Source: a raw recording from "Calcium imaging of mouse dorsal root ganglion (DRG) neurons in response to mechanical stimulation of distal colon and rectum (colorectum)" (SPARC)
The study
The authors image mouse dorsal root ganglia (DRG) to characterize how sensory neurons serving the distal colon and rectum (colorectum) respond to chemical stimuli, and where those neurons lie. Mechanical stimuli, distension and mucosal shear, were given first.

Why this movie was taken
It is one of many recordings across ganglia, mice and stimuli, and was not chosen for what it shows. It films an L2 DRG of mouse 20200701 (female, 29.7 weeks, saline group), live ex vivo and still connected to the colorectum. VGLUT2 sensory neurons express the calcium sensor GCaMP6f (brighter when calcium rises); widefield. The stimulus, read from the file name, is probably graded distension (steps from 15 to 60 mmHg); onset times are not recorded. Only a small share of the neurons serve the colon. Top: fluorescence as deposited, reduced in size. Bottom: same field, aligned, each spot's rise over baseline relative to its surroundings (black none, white 4%), lightly smoothed; it hides field-wide changes, and focus shifts, movement or debris can light it up. Rings or crescents there are probably dust. 175 frames, 0 to 34.8 s, one in 12 kept, so brief events can be missed. Scale not recorded.

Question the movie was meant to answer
Do any neurons in this ganglion change their calcium signal during the stimulus, and if so which, when and how?

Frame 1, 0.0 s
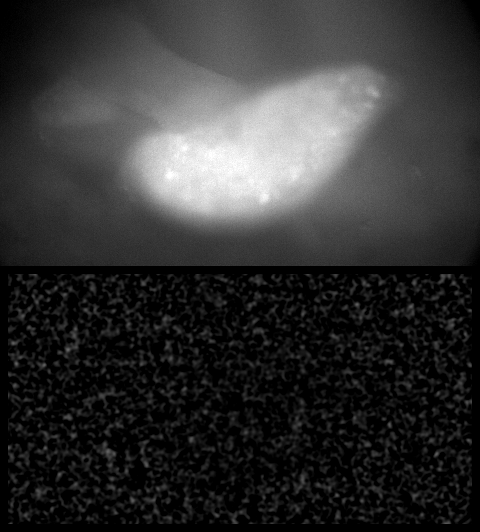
This lumbar ganglion holds the cell bodies of sensory neurons. Each sends one axon branch out to a target such as skin, muscle or viscera, and another into the spinal cord, where VGLUT2 neurons release glutamate. The few that serve the colorectum at L2 probably reach it through the lumbar splanchnic nerves. In such afferents, stretch of the gut wall opens mechanosensitive channels in the endings. Spikes then travel centrally and also invade the soma, where voltage-gated calcium channels open and GCaMP6f brightens, typically within a fraction of a second. Soma fluorescence therefore stands in for firing that begins far away in the gut, and distension should pick out a few scattered neurons, with higher pressures perhaps recruiting more.

At the start, the ganglion shows no neuron clearly responding. Densely packed, overlapping somata give it a diffuse glow, and fainter tissue beside it is probably nerve or root. A few somata stand out at both ends and along the convex margin, but steady brightness may reflect more sensor, a shallower position, higher resting calcium or autofluorescence rather than firing. The change map is mostly fine mottling, probably noise. One compact, soma-sized speck in the blunt half barely exceeds it; it could be a neuron already holding some calcium, or chance, and needs to be followed. Whether pressure has already been applied is unknown.

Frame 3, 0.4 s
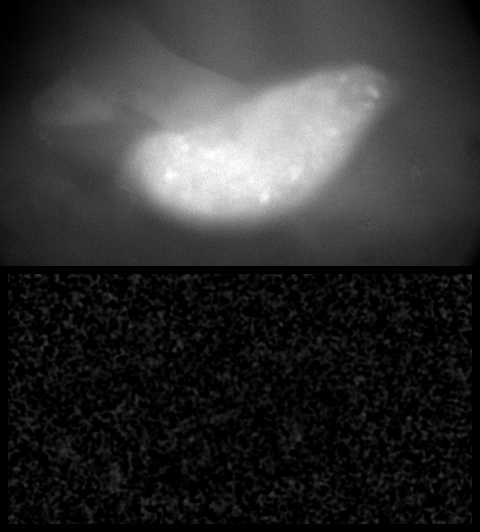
One sensory neuron in the blunt half may be clearing calcium from spikes fired before the recording began. Its compact speck stays in one place and dims, from about 1.6% above its local resting level at 0.0 s to 0.9% at 0.4 s, while the surrounding mottling rearranges as noise should. In intact mouse ganglia, GCaMP6f in these somata usually returns to baseline within one to two seconds of firing (PMC6513768), so the speed fits. A decay without a visible onset, at the very start of the recording, is still weak evidence. A faint, diffuse patch also persists just beyond the ganglion's blunt end, but it is too poorly bounded to assign to a neuron and could come from slight movement or focus drift.

The same somata stay bright at both ends and along the convex margin, so nothing yet links their brightness to new firing. Either the gut wall has not yet been stretched enough to drive the colorectal afferents here, or any that respond lie too deep or fire too little to detect.

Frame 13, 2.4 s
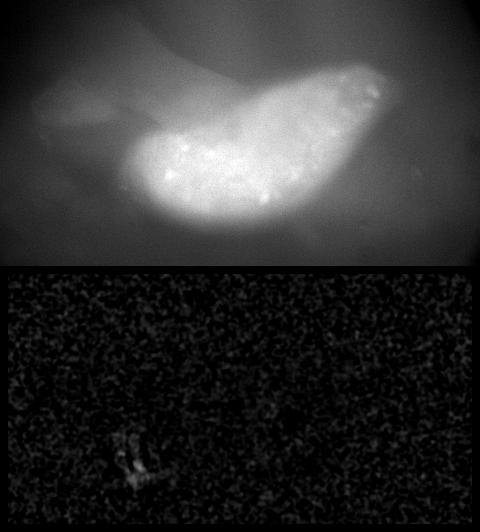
The neuron in the blunt half now probably fires a few spikes. At the site of the speck that faded at the start, a compact spot is absent through 1.2 s, jumps to about 2% above rest at 1.4 s, holds at 1.6 s and sinks into the noise by about 2.0 s. A rise within one 0.2 s step and a slower fall in the same place is what calcium entry and clearance in one soma would give. A single spike usually brightens such somata by more than 3% (PMC6513768), so one or two spikes diluted by the glow of neighbours could be enough. The blunt-end margin is almost quiet at 1.4 s, so movement explains it poorly, but one small transient cannot show what drove it.

The branching strands along that margin probably reflect tissue shifting. They show faintly at 0.8 and 1.0 s, are nearly lost from 1.4 to 2.0 s, then return stronger and in a different form by 2.4 s. A spiking neuron should fill a rounded soma and fade smoothly, so an edge, capsule or loose tissue moving where brightness falls steeply is likelier than calcium in a nerve fibre.

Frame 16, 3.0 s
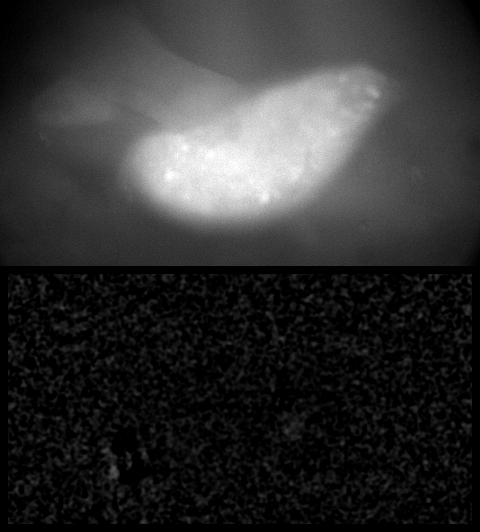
The blunt-half neuron is back at rest and no other neuron responds, while the marginal signal looks more clearly like tissue movement. The strands at the blunt end nearly vanish by 2.8 s, and by 3.0 s a weaker patch and slivers lie mostly farther out, around a smooth dark zone where the strands had been. Brightening beside a local drop, reversing within about half a second, is what a shifting edge or a loose fragment would produce. Calcium held in one soma or fibre should stay in place and decay, so the fibre or marginal-soma explanation weakens further. What moves the tissue is unknown; distension could tug on the attached nerve, but nothing here shows that.

Inside the ganglion, a faint, diffuse patch toward the convex side, beyond mid-length from the blunt end, is barely visible at 2.8 s and slightly clearer at 3.0 s. It could be a deeper, blurred neuron beginning to fire, but it barely exceeds the noise and needs to persist or grow in place.

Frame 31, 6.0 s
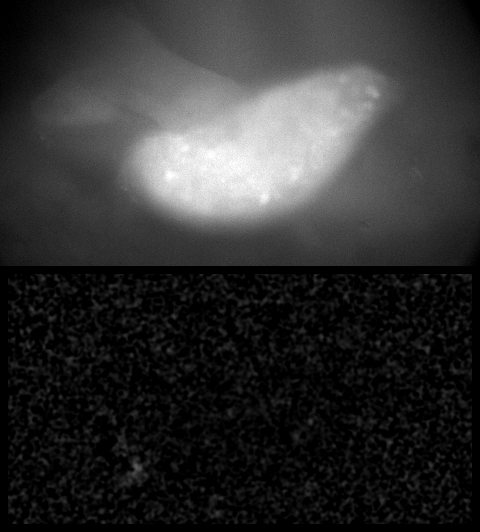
No sensory neuron gives a new calcium response, and the interior patch that I suggested at 3.0 s might be a deeper neuron now looks more like movement. It is lost by 3.6 s, returns at 4.0 s, is strongest at 4.4 s beside a darkened strip, then fades and is gone by 6.0 s. The marginal signal at the blunt end rises and falls almost in step with it, strongest at 4.2 to 4.4 s. Two separate sites sharing this timing, each paired with a local drop, suggest that both are displaced together, with the blunt-end margin swinging farther than the body of the ganglion. Linked firing is possible, but would not explain the drops.

At 6.0 s the marginal patch lies roughly where the dark zone had been, as if the displacement had reversed; dust left behind by alignment could add to this. With no heartbeat or breathing ex vivo, perfusion flow or tugging from the attached gut could drive it, but neither is shown.

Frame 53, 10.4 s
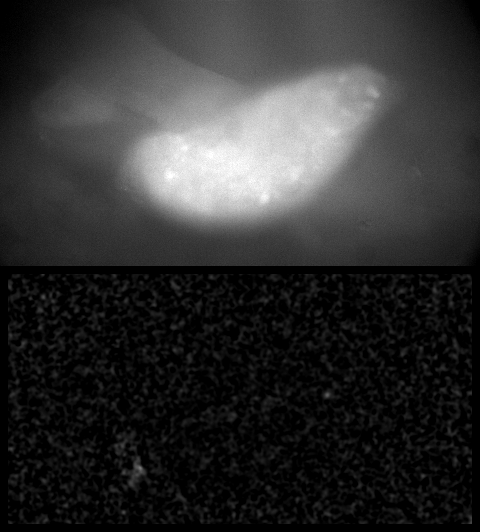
Two further neurons inside the ganglion give small signals that probably report firing. One, near mid-length toward the concave side, builds from about 9.2 s to a peak of roughly 1.5% at 9.4 to 9.8 s and fades by 10.4 s. The other, farther toward the tapered end, climbs gradually out of the noise from about 9 s and stands out as a compact spot by 10.2 to 10.4 s. The first has the rise and fall of a short burst; the second looks more like low-rate spikes adding calcium faster than the soma removes it. Both are rounded and stay in place, as cell bodies would, but they are faint, the first could still be noise, and nothing shows whether either neuron serves the colorectum. The blunt-half neuron stays silent.

At the blunt end, the marginal signal is strong at 6.2 s, weakens at 6.8 and 8.2 s, is stronger at 7.4 s and from 8.8 to 9.6 s, and recovers at 10.4 s after a lull. Its irregular, changing outline still fits a shifting edge better than firing, and its return to nearly the same place makes a passing loose fragment less likely.

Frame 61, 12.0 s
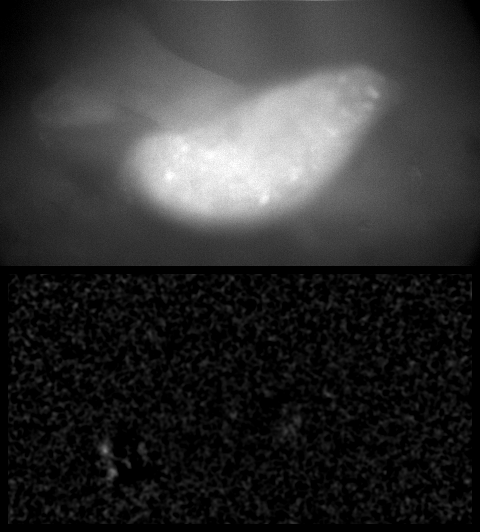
The sensory neuron toward the tapered end keeps its calcium raised, which makes it the longest-lasting candidate so far. The compact spot seen there at 10.4 s stays in the same place through 11.2 s, dims at 11.4 s and then holds at a lower level, just above the noise, to 12.0 s. A partial fall to a plateau fits a few spikes followed by occasional ones, rather than one burst that clears completely. It also holds steady while the blunt-end margin weakens and then returns at 11.4 s, so it does not simply follow the tissue movement. Still, it is very faint, and a single episode cannot show that the cell serves the colorectum or answered distension.

By 12.0 s the tissue has probably shifted again. Within 0.2 s, marginal patches appear farther out beside a darkened zone, and the diffuse interior patch toward the convex side returns with them. This repeats the pairing seen around 4.4 s, strengthening movement over a deeper firing neuron as its explanation.

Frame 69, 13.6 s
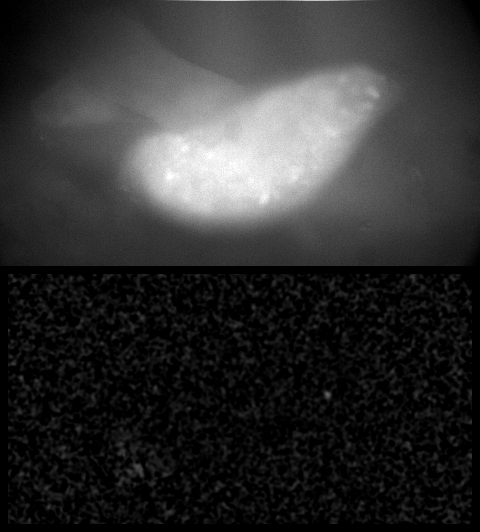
The candidate neuron toward the tapered end is probably firing more strongly again, which makes it the most sustained calcium response so far. A compact spot at what appears to be the same site is barely above the noise at 12.0 to 12.8 s, then clear from 13.0 s and brightest at 13.6 s, about 2% above rest. This fits calcium entering one soma with a new burst of spikes, or with low-rate firing that outpaces clearance. The rise is small, but in widefield the glow of surrounding somata would dilute it.

The timing also separates this cell from the tissue movement. The shift peaks at 12.2 s, when the marginal patches and the diffuse convex-side patch strengthen together, and it has largely reversed by 12.8 s; the spot grows only afterwards. A weak, irregular marginal signal returns by 13.6 s, but the convex-side patch does not. Repeated activity could reflect gut stretch or spontaneous firing, and without onset times these cannot be distinguished.

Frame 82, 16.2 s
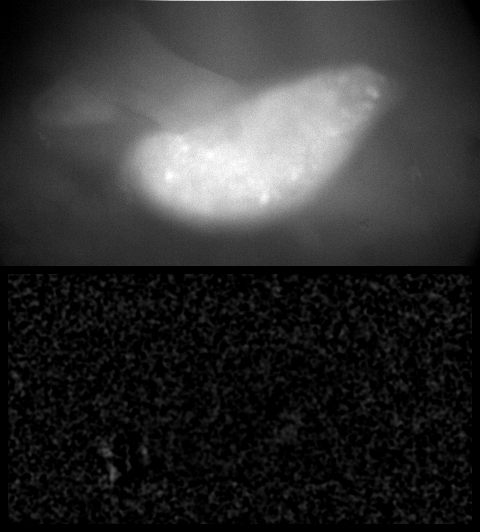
The neuron toward the tapered end lets its calcium fall and then probably fires again at a lower level. Its spot dims from 13.6 s to the noise by about 14.4 s, is raised again at the same site from 14.6 to 15.4 s, and is lost by 15.8 s. A fall over about 0.8 s suits these cells, since in intact mouse ganglia GCaMP6f clears fast enough to separate spikes at up to 4 Hz (PMC6513768). Together with the earlier rises, the neuron has shown some seven seconds of fluctuating calcium since about 9 s, as sparse, uneven firing would give. Its signal remains small, so noise still blurs the individual bursts.

The tissue is probably moving again. The blunt-end margin quiets by 14.8 s, then separate patches flanking a darkened zone appear at 15.4 s, fade at 15.8 s and return more strongly at 16.2 s. The diffuse convex-side patch accompanies both episodes, as in earlier shifts. No group of neurons is recruited.

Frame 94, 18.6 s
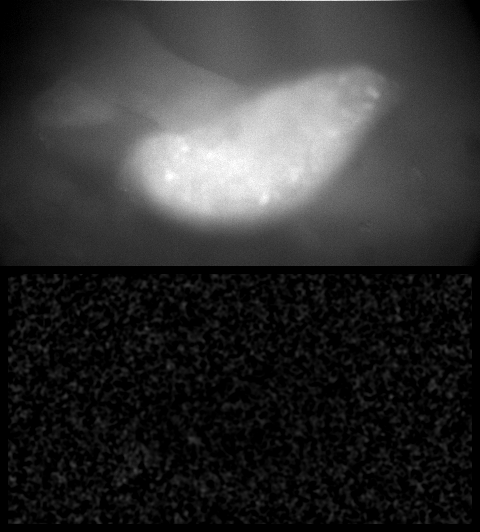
The blunt-half neuron probably begins to fire again at 18.6 s, at the same site as its transient at 1.4 s. Its compact spot is at noise level through 18.4 s and then rises by about 1.4% in one 0.2 s step, while the blunt-end margin shows only a faint, broad patch. A second rise in exactly the same place after about 17 s of rest is hard to blame on noise, and it now needs to decay in place.

Around it the tissue shifts once more and settles back. The flanking patches and the diffuse convex-side patch are lost by 16.6 s, return most strongly around a darkened zone at 17.4 s, and fade through 18.2 s. By 18.6 s the faint patch lies roughly where that zone had been, the same reversal as at 6.0 s. The shifts recur irregularly, about a second apart lately. Colonic contractions are usually slower, so perfusion flow or vibration is perhaps likelier than gut tugging, though the cause remains unseen.

The neuron toward the tapered end is quiet after its seven seconds of activity.

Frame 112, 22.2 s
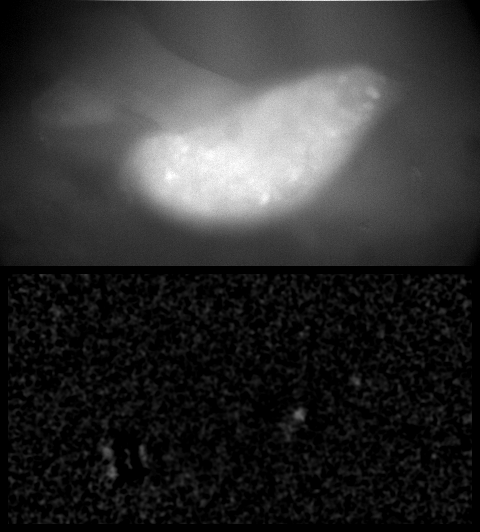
Two neurons give calcium signals here in turn. The blunt-half neuron holds its 18.6 s rise at 18.8 s and clears it by about 19.4 s, the graded decay expected after a few spikes. Then a neuron in the interior, beyond mid-length from the blunt end, gives the strongest soma-like signal so far. Its compact spot, absent at 21.0 s, appears at 21.2 s, reaches about 2% by 21.6 s and stays near that level to 22.0 s. Because it peaks while the blunt-end margin is still fairly quiet, spikes invading the soma and opening its calcium channels explain it better than movement.

By 22.2 s the tissue shifts again, with marginal patches flanking a dark zone, and this probably adds the spot's faint tail toward the blunt end. A weaker spot appears at 22.2 s nearer the tapered end, farther out than the neuron that was active until 15.4 s. It could be another neuron, movement or noise. Distension could be recruiting these cells, but without stimulus times that cannot be tested.

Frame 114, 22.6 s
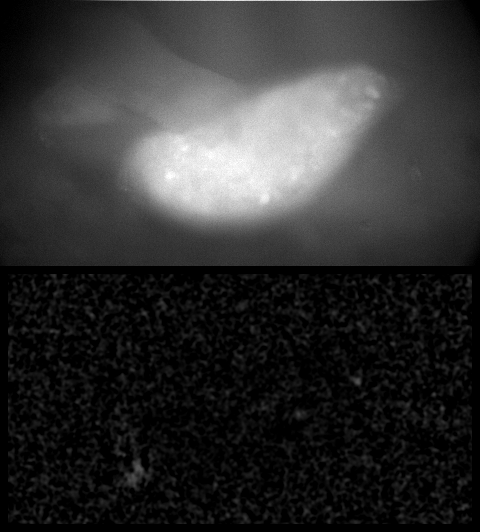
Two sensory neurons look more likely to be firing, because their compact spots outlast the tissue shift. At 22.4 s the blunt-end margin is nearly quiet and the tissue seems close to its resting position, yet the interior neuron beyond mid-length is still raised, and the spot near the tapered end is brighter than at 22.2 s, at about 2%. Calcium held in a soma would behave this way. The interior spot's tail vanishes with the marginal patches, so it was probably movement.

By 22.6 s the tissue has probably swung the other way, since a marginal patch fills the former dark zone. The interior spot keeps dimming, to about half its peak some 0.6 s after it was brightest, which fits clearance of calcium after a short burst. The spot near the tapered end weakens less. It lies farther out than the neuron active from about 9 to 15 s, so it is probably a separate cell. Near-simultaneous activity could reflect shared gut input, but neither cell is linked to distension.

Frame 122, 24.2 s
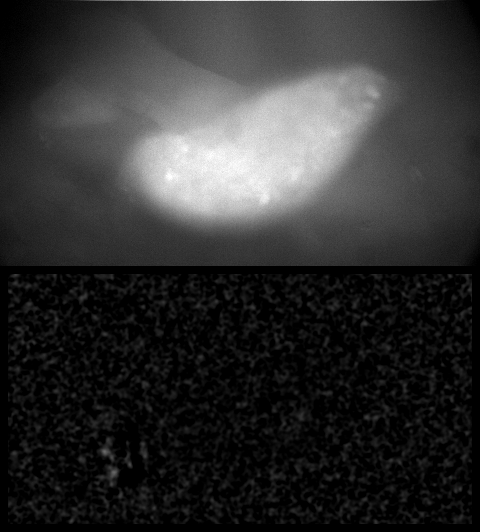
Both recent transients end, and the neuron toward the tapered end that was active from about 9 to 15 s is probably active again. The interior neuron's spot sinks into the noise through 23.0 s, completing a fall of about a second that fits calcium clearance, while the outer spot fades quickly and is lost by 23.0 s. Between these two sites, a small spot at the earlier tapered-end position grows from 23.0 s to about 1.5% at 23.4 s and drops back to noise level by 24.0 s. Its rise coincides with a tissue shift, so part of it could be displacement, but this cell has brightened before without one.

The tissue seems to hold a displaced position before swinging back. The blunt-end marginal patch strengthens from 23.2 to 23.6 s, together with an interior patch on the concave side of a darkened area. That area occupies the usual place of the convex-side patch, so light and dark have exchanged places there, as displacement would produce. Both collapse by 24.0 s, and flanking patches replace them at the margin by 24.2 s. No wide recruitment of neurons is evident.

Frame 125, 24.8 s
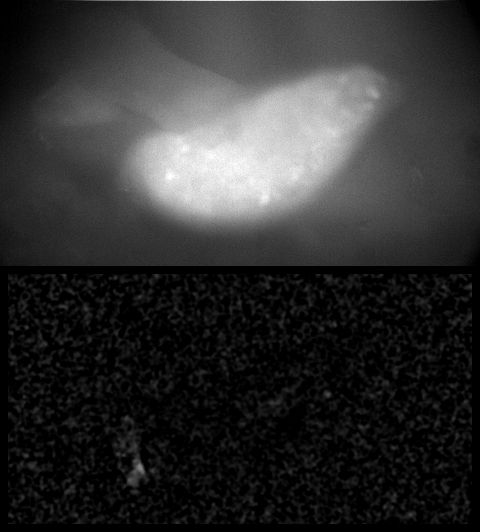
The tissue swings through its resting position to the opposite displacement, while the neuron toward the tapered end raises its calcium again without simply following this movement. The flanking patches at the blunt end weaken by 24.4 s and are almost gone at 24.6 s. By 24.8 s a marginal patch fills the former dark zone, and an interior patch returns on the concave side of a darkened area, as at 23.6 s. This alternation, completed within about 0.6 s, again fits tissue rocking rather than calcium clearing from a group of somata.

The compact spot is barely above noise at 24.4 s, present at 24.6 s before the new shift is full, and clearer at the same site at 24.8 s. It is the cell that brightened at 23.4 s and from about 9 to 15 s, so a few spikes loading one soma are likely, though the gain at 24.8 s coincides with the shift and part of it could be displacement. It needs to outlast the shift. No wider recruitment by distension is evident.

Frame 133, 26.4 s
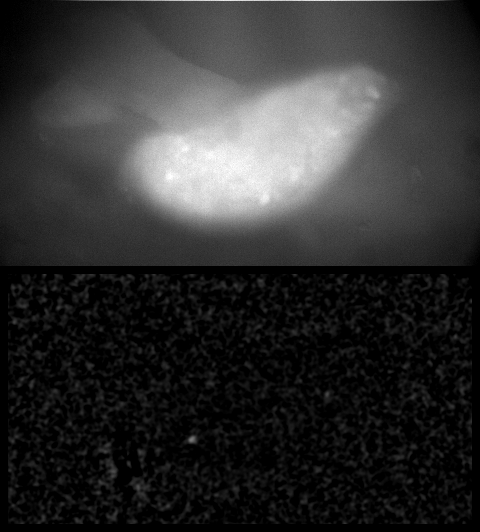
The sensory neuron in the blunt half now fires clearly, at the same site as its small transients at 1.4 and 18.6 s. Its compact spot is faint at 25.6 s, distinct at 25.8 s while the blunt-end margin is almost still, and much brighter at 26.2 s, about 3% above rest. It stays bright at 26.4 s even though the tissue swings to the opposite displacement, with the marginal patch giving way to flanking patches around a dark zone. A moving bright soma should change with that reversal, so calcium entry is far more likely. The two-step build-up suggests repeated spikes rather than one.

The neuron toward the tapered end passes the test set at 24.8 s: its spot persists after the shift subsides, peaks at 25.6 s while the margin is quiet, then weakens but remains just above noise at 26.4 s. That fits continued sparse firing. The two cells therefore overlap in time, perhaps because both are driven by gut stretch, but coincidence of independent, spontaneous firing remains possible.

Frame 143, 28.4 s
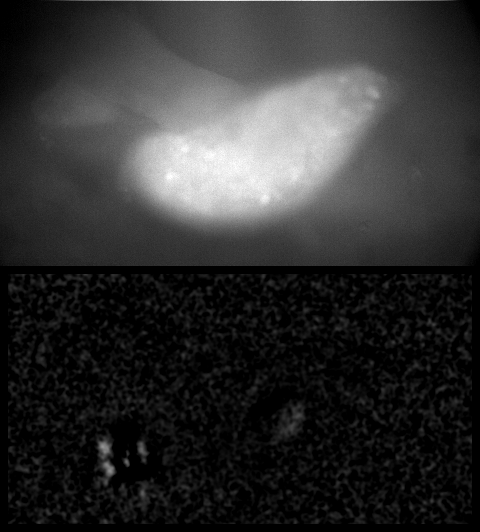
The blunt-half neuron fires a second brief burst about a second after the first. Its spot falls nearly to the noise at 26.8 s, brightens within 0.2 s at 27.2 s to about 3.5% above rest, is still bright at 27.4 s with the tissue almost still, and fades through 27.8 s to noise level by 28.0 to 28.2 s. Fluorescence halves in about 0.3 to 0.4 s after each peak. That is fast but plausible for a DRG soma, because in intact mouse ganglia GCaMP6f separates individual spikes at up to 4 Hz and a single spike usually adds more than 3% (PMC6513768). Each rise may therefore report only one or a few spikes.

From 28.0 to 28.4 s the tissue shifts strongly again: flanking patches grow around a dark zone at the blunt-end margin, in step with the diffuse convex-side patch. The blunt-half spot dims rather than brightening with them. The tapered-end neuron fades to the noise, and no group of neurons is recruited.

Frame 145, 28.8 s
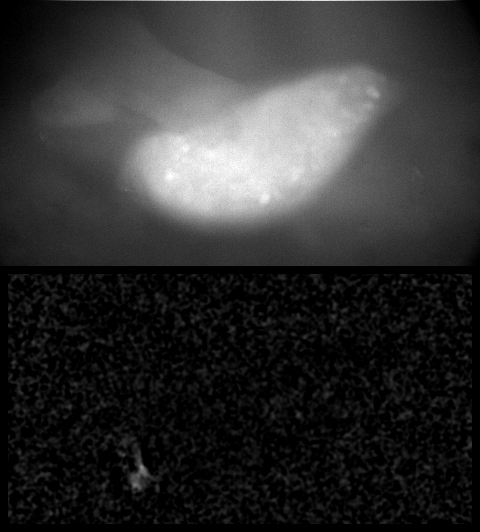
The tissue rocks back from its displaced position and slightly past rest, and no sensory neuron shows a new calcium response. The flanking patches at the blunt-end margin and the diffuse convex-side patch weaken together by 28.6 s. By 28.8 s both are gone, and a branched strand occupies part of the former dark zone and its border nearest the ganglion. A fall and reversal within 0.4 s fits an edge moving through focus or sideways better than calcium leaving somata or a fibre.

The convex-side patch belongs only to the phase with flanking patches. In the opposite phase, as at 23.6 and 24.8 s, a patch on the concave side of its place brightens instead and its own place darkens. One back-and-forth swing would therefore explain both the margin and the interior.

The blunt-half and tapered-end neurons both stay within the noise. Any firing there has probably stopped or is too sparse to detect, and there is still no sign of sustained recruitment by distension.

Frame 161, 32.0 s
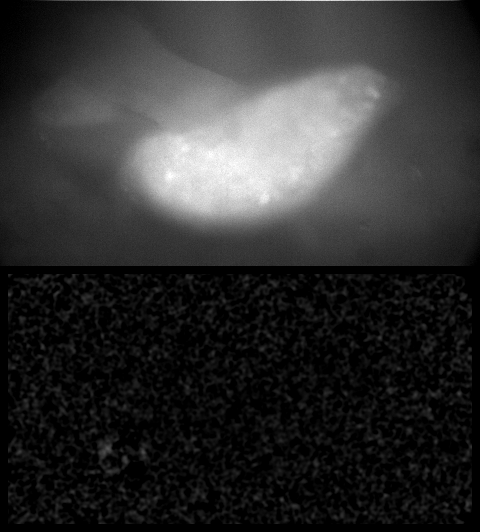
The neuron in the blunt half now gives its largest transient, rising quickly and decaying as calcium clearance should. Its compact spot, at the same site as before, is absent at 28.8 s, brightest at 29.4 s at about 5% above rest, dimmer at 29.8 s and faint at 30.2 s. That fits a short spike burst loading the soma, followed by calcium removal with a half-time of about 0.5 s. Before it has cleared, a second rise of about 4% starts at 30.6 s, peaks at 30.8 s, fades by 31.4 s and is lost by 32.0 s, perhaps from slightly fewer spikes.

Movement explains this poorly: the marginal signal weakens as the spot first appears, and stays strong at 31.4 s as the spot fades. The repeated fast rise and graded decay also makes an imaging artefact unlikely.

The tissue meanwhile rocks again, the blunt-end pattern switching to weak patches around a dark zone by 32.0 s. Repeated bursts in one cell could reflect gut stretch or spontaneous firing; no others clearly join it.

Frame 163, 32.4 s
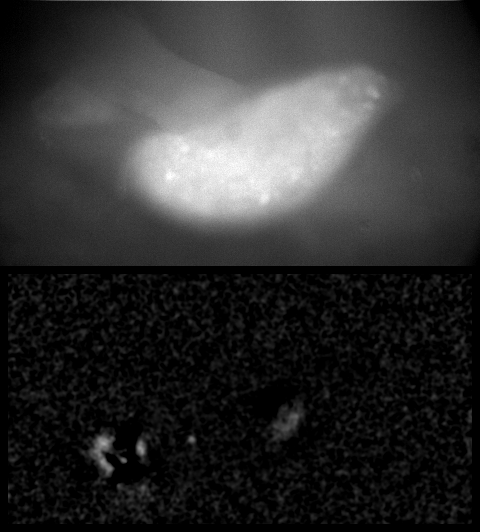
The blunt-half neuron is probably firing again, at the same site. Its spot is at most a trace at 32.2 s, then compact and distinct at 32.4 s, as expected if a few spikes let calcium into one soma. With the rises near 26.2, 27.2, 29.4 and 30.8 s, this suggests brief bursts every one to two seconds. That could be low-rate firing driven by held gut stretch, or spontaneous activity.

Movement is a real confound, because the tissue shifts strongly at the same time. Flanking patches around a dark zone at the blunt-end margin are already strong by 32.2 s, and the diffuse convex-side patch grows beside a darkened strip through 32.4 s. However, the spot brightens mainly after the margin has changed, and a similar shift at 28.0 to 28.4 s came without it, so displacement alone explains it poorly. A slow decay would strengthen the case. No other neuron clearly joins.

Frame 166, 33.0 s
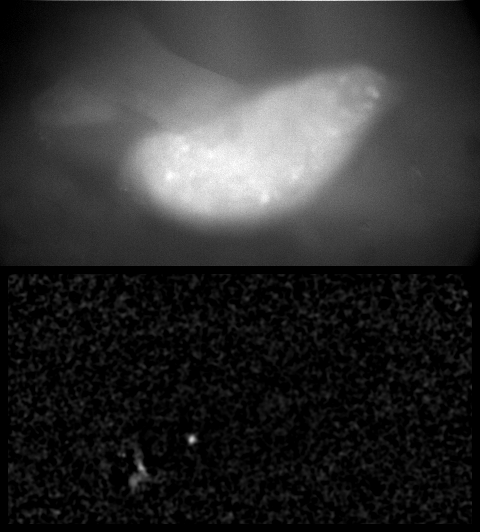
The blunt-half neuron fires a second time before it has cleared the calcium from 32.4 s. Its fluorescence falls from about 3% above rest at 32.4 s to about 1.5% at 32.8 s, then jumps to about 5% at 33.0 s; smoothing in time blends the two in the change map into one climb. Two separate bursts 0.6 s apart, the second perhaps with more spikes and adding to calcium left by the first, explain this better than a steady build-up.

Over the same time the tissue swings back. The flanking marginal patches and the diffuse convex-side patch weaken together by 32.8 s, and by 33.0 s the convex-side patch is gone and a strand fills part of the former dark zone. The neuron's signal therefore appears in opposite displacements, which argues against a shifted bright soma, although part of the last jump may come from the cell returning to better focus. No other neuron clearly joins, and a link to distension remains unproven.

